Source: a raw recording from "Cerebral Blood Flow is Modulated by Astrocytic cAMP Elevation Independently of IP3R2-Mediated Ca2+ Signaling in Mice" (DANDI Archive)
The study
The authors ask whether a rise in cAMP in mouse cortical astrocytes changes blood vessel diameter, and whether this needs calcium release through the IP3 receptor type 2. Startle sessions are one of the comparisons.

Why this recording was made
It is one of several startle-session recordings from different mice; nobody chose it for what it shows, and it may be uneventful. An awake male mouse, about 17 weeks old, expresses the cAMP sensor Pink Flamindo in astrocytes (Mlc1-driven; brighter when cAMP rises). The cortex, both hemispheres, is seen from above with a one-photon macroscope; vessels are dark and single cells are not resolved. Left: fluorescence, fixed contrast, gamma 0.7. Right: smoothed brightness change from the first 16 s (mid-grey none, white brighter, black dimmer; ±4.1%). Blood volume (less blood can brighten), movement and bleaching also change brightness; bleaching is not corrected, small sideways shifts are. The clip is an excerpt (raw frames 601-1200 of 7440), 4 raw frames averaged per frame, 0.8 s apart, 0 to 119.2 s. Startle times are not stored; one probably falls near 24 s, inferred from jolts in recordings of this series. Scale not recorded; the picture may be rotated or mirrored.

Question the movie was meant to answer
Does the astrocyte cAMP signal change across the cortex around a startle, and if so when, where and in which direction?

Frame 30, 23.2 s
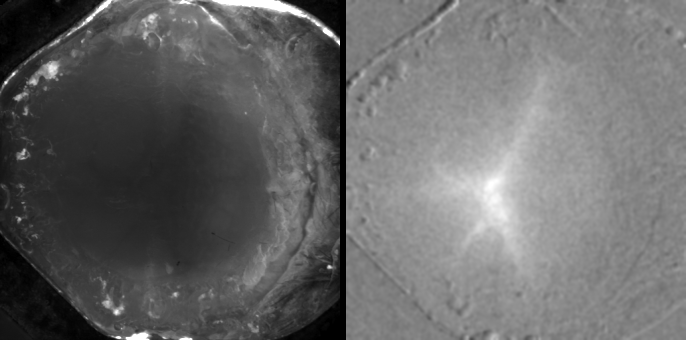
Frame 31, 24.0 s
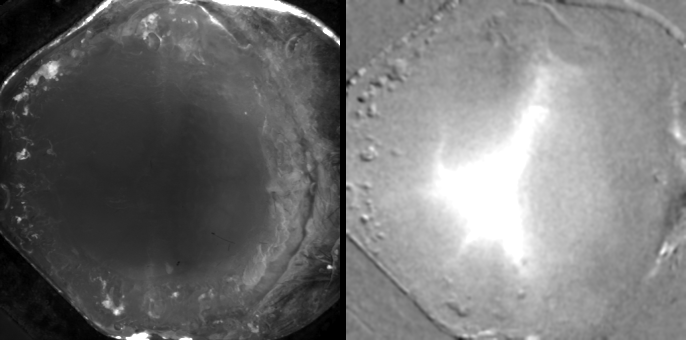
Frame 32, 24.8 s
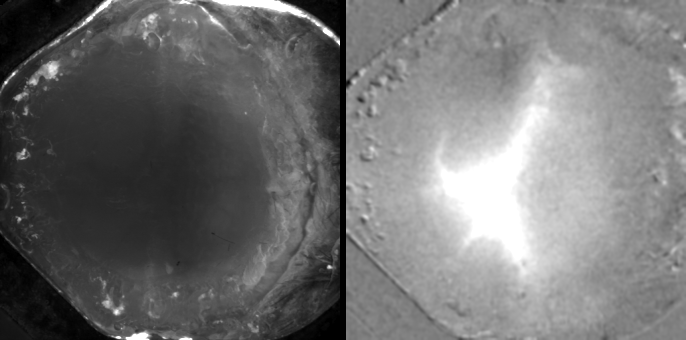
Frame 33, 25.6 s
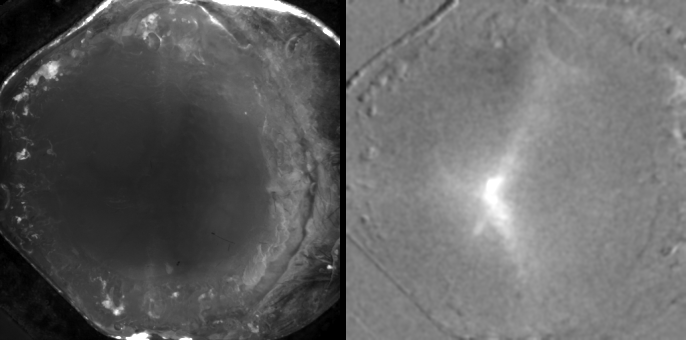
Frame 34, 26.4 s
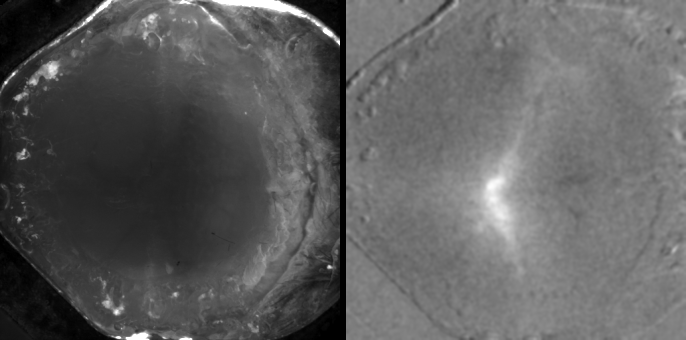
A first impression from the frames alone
Sinuses brighten twice after one jolt, and only the first phase comes with strong rim movement. Seen: the Y brightens within one 0.8 s step at 23.2 s, passes the upper limit at 24.0 s and has mostly collapsed by 26.4 s. It then builds again from about 27-28 s, peaks near 32-33.6 s and decays over tens of seconds. The rim's paired edges are strong in the first phase and weak in the second. Inference: two mechanisms share one venous route. The first could be a pressure or displacement squeeze. The second could be sustained loss of sinus blood, from venous narrowing, reduced inflow or lower downstream pressure. A sinus has no astrocyte endfeet, so this signal warns that a cAMP sensor map can be dominated by dural veins. A depth shift remains possible for both phases, though the late waxing and waning of the signal argues against a fixed one.

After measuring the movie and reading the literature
Brain's draining veins lighten twice after a startle
Just after a probable startle, the large veins draining a mouse's brain brighten for about two seconds while the skull edge moves and then again, more slowly, while the edge is still, which more likely reflects less blood in the veins than a chemical change in astrocytes.

The cause is untested: no blood, pressure, depth, body-movement or insensitive-dye record exists here. What is seen is a double brightening. Blood in a venous sinus absorbs light from the fluorescent tissue around it, so an emptier sinus should look brighter. In this mouse the junction rises from 0.2% to 8.5% within two frames at 23-24 s, falls to 3.2% at 26.4 s, rises to 5.1% at 32-33.6 s and fades over more than a minute. The display clips the first peak, so these values come from the left panel.

The movement contrast holds in this movie. Local rim motion is far above noise in the four frames of the first phase and absent afterwards. A step at 28.8 s is uniform across the picture and follows the start of the second rise, so it is probably registration. Sideways movement is too small to make the signal, and averaging four raw frames cannot make two peaks 8 s apart. Motion below about 0.02-0.05 px would be missed.

Several measurements narrow the two-mechanism reading. The whole cortex dims at the trough and recovers, possibly hyperaemia, though it falls below baseline in only three of five mice. After subtracting it, the main sinus still goes 5.0 to 2.6 to 3.7%, so about half of the raw second rise is shared; against the nearby flank only 0.4% remains. All five mice show two raw peaks, but a sinus-specific second rise is clear in three, and the rim is quiet during it in only two, the main mouse and rec_16130209. Rim motion also fails as a general marker of the fast phase: a 2.9% spike in rec_16130214 has a silent rim, and a 6-7% plateau in rec_16130213 has little. Most brief spontaneous events end without a second rise; one, at 104 s in rec_16130213, is followed by one.

The best explanation is fast, movement-related emptying of the sinuses on top of a slower venous loss, with a field-wide dip deepening the gap. That it is blood is inferred from the lit tributaries, the speed, and the nearest paper, PMC11931294, where draining and meningeal veins lose haemoglobin at locomotion onset. Two-photon Pink Flamindo rarely responds to air-puff startle, so cAMP on the sinuses is unlikely. The slow broad brightening to the right may include cAMP and was not tested. One sustained brightening cut by a field-wide dip remains a strong rival.

The source article could not be read. What may be new is the startle and the slower second phase at the confluence, counted in two of five mice, one startle each. Averaging every startle in the full files, with body recordings and a cAMP-insensitive red fluorophore, would decide.

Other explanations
1. One sustained sinus brightening cut by a field-wide dip, plus a brief movement peak. The dip carries about half the raw second rise, and in 2 of 5 mice no clear sinus-specific second rise is left. Against: 3 of 5 mice keep one, and rec_16130210 keeps it with almost no cortical dip. About 35%.
2. Depth or focus change. For: phase 1 coincides with a tiny scale change (-0.14e-3). Against: rim contrast changes by ≤0.2% and the pattern follows veins. About 10% for phase 1, 5% for phase 2; brain movement under a still skull is not excluded.
3. Astrocyte cAMP. Phase 1 about 1%, too fast. Phase 2 on the Y about 10%; PMC6981284 rarely saw cAMP responses to startle. The broad slow brightening right of the Y (to about 1.5%) could include cAMP; untested.
4. A second jolt at 27-28 s: z ≤2 at f34-36; about 5%, limited by 0.02-0.05 px sensitivity.
5. Continued body tension or walking holding the sinuses narrow: not excluded, about 30%; it overlaps with the best reading, as a possible cause of the slow loss.
6. Lateral movement, clipping or mask selection: excluded as causes of the two peaks here.

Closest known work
PMC11931294 (opened; passages, Results, part of Discussion): in awake mice locomotion onset causes a fast haemoglobin fall in sagittal draining and meningeal veins, before arterial increase; meningeal veins do not exceed baseline afterwards. Nearest. Same: fast venous blood loss with movement. Differs: locomotion, 5 s analysis window, somatosensory window. Left as new: startle, the sinus confluence, and a slower second phase with a still rim, in 2 of 5 mice.
PMC4181491 (opened, abstract): most dural vessels constrict during locomotion (-11.2%), pial vessels dilate. Same direction; no startle, no two phases.
Gao & Drew 2016 (PMC4764666; tried, not in the open collection; known only as cited in PMC11931294): long-lasting dural constriction with locomotion, linked to intracranial pressure.
PMC12119086 (opened, passages): activity-independent GFP brightens about 1% at locomotion onset, consistent with vasoconstriction; sagittal sinus suspected to contribute. Same warning, different sensor and behaviour.
PMC6981284 (opened, passages): two-photon Pink Flamindo rarely responds to air-puff startle. Supports a non-cAMP reading.
PMC13408869 (opened, passages): wide-field fluorescence as a blood-volume readout in Mlc1 mice, dimmer meaning more blood.

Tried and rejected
Right-panel junction values saturate, so the left panel was used. Edge strength against baseline was rejected as a motion index because one permanent displacement (rec_16130213, 0.7 px at f34) keeps it high; frame-to-frame motion without uniform shift replaced it. The f37 step is a uniform shift, not a clear jolt. Width as a phase separator failed on the arms. Rim motion as a general separator failed. My first sinus mask was drawn from second-phase frames; an onset mask gave the same result in the main movie and the same three mice. The automatic peak finder mislabelled a brief dip in rec_16130213 as the trough; I did not count it.

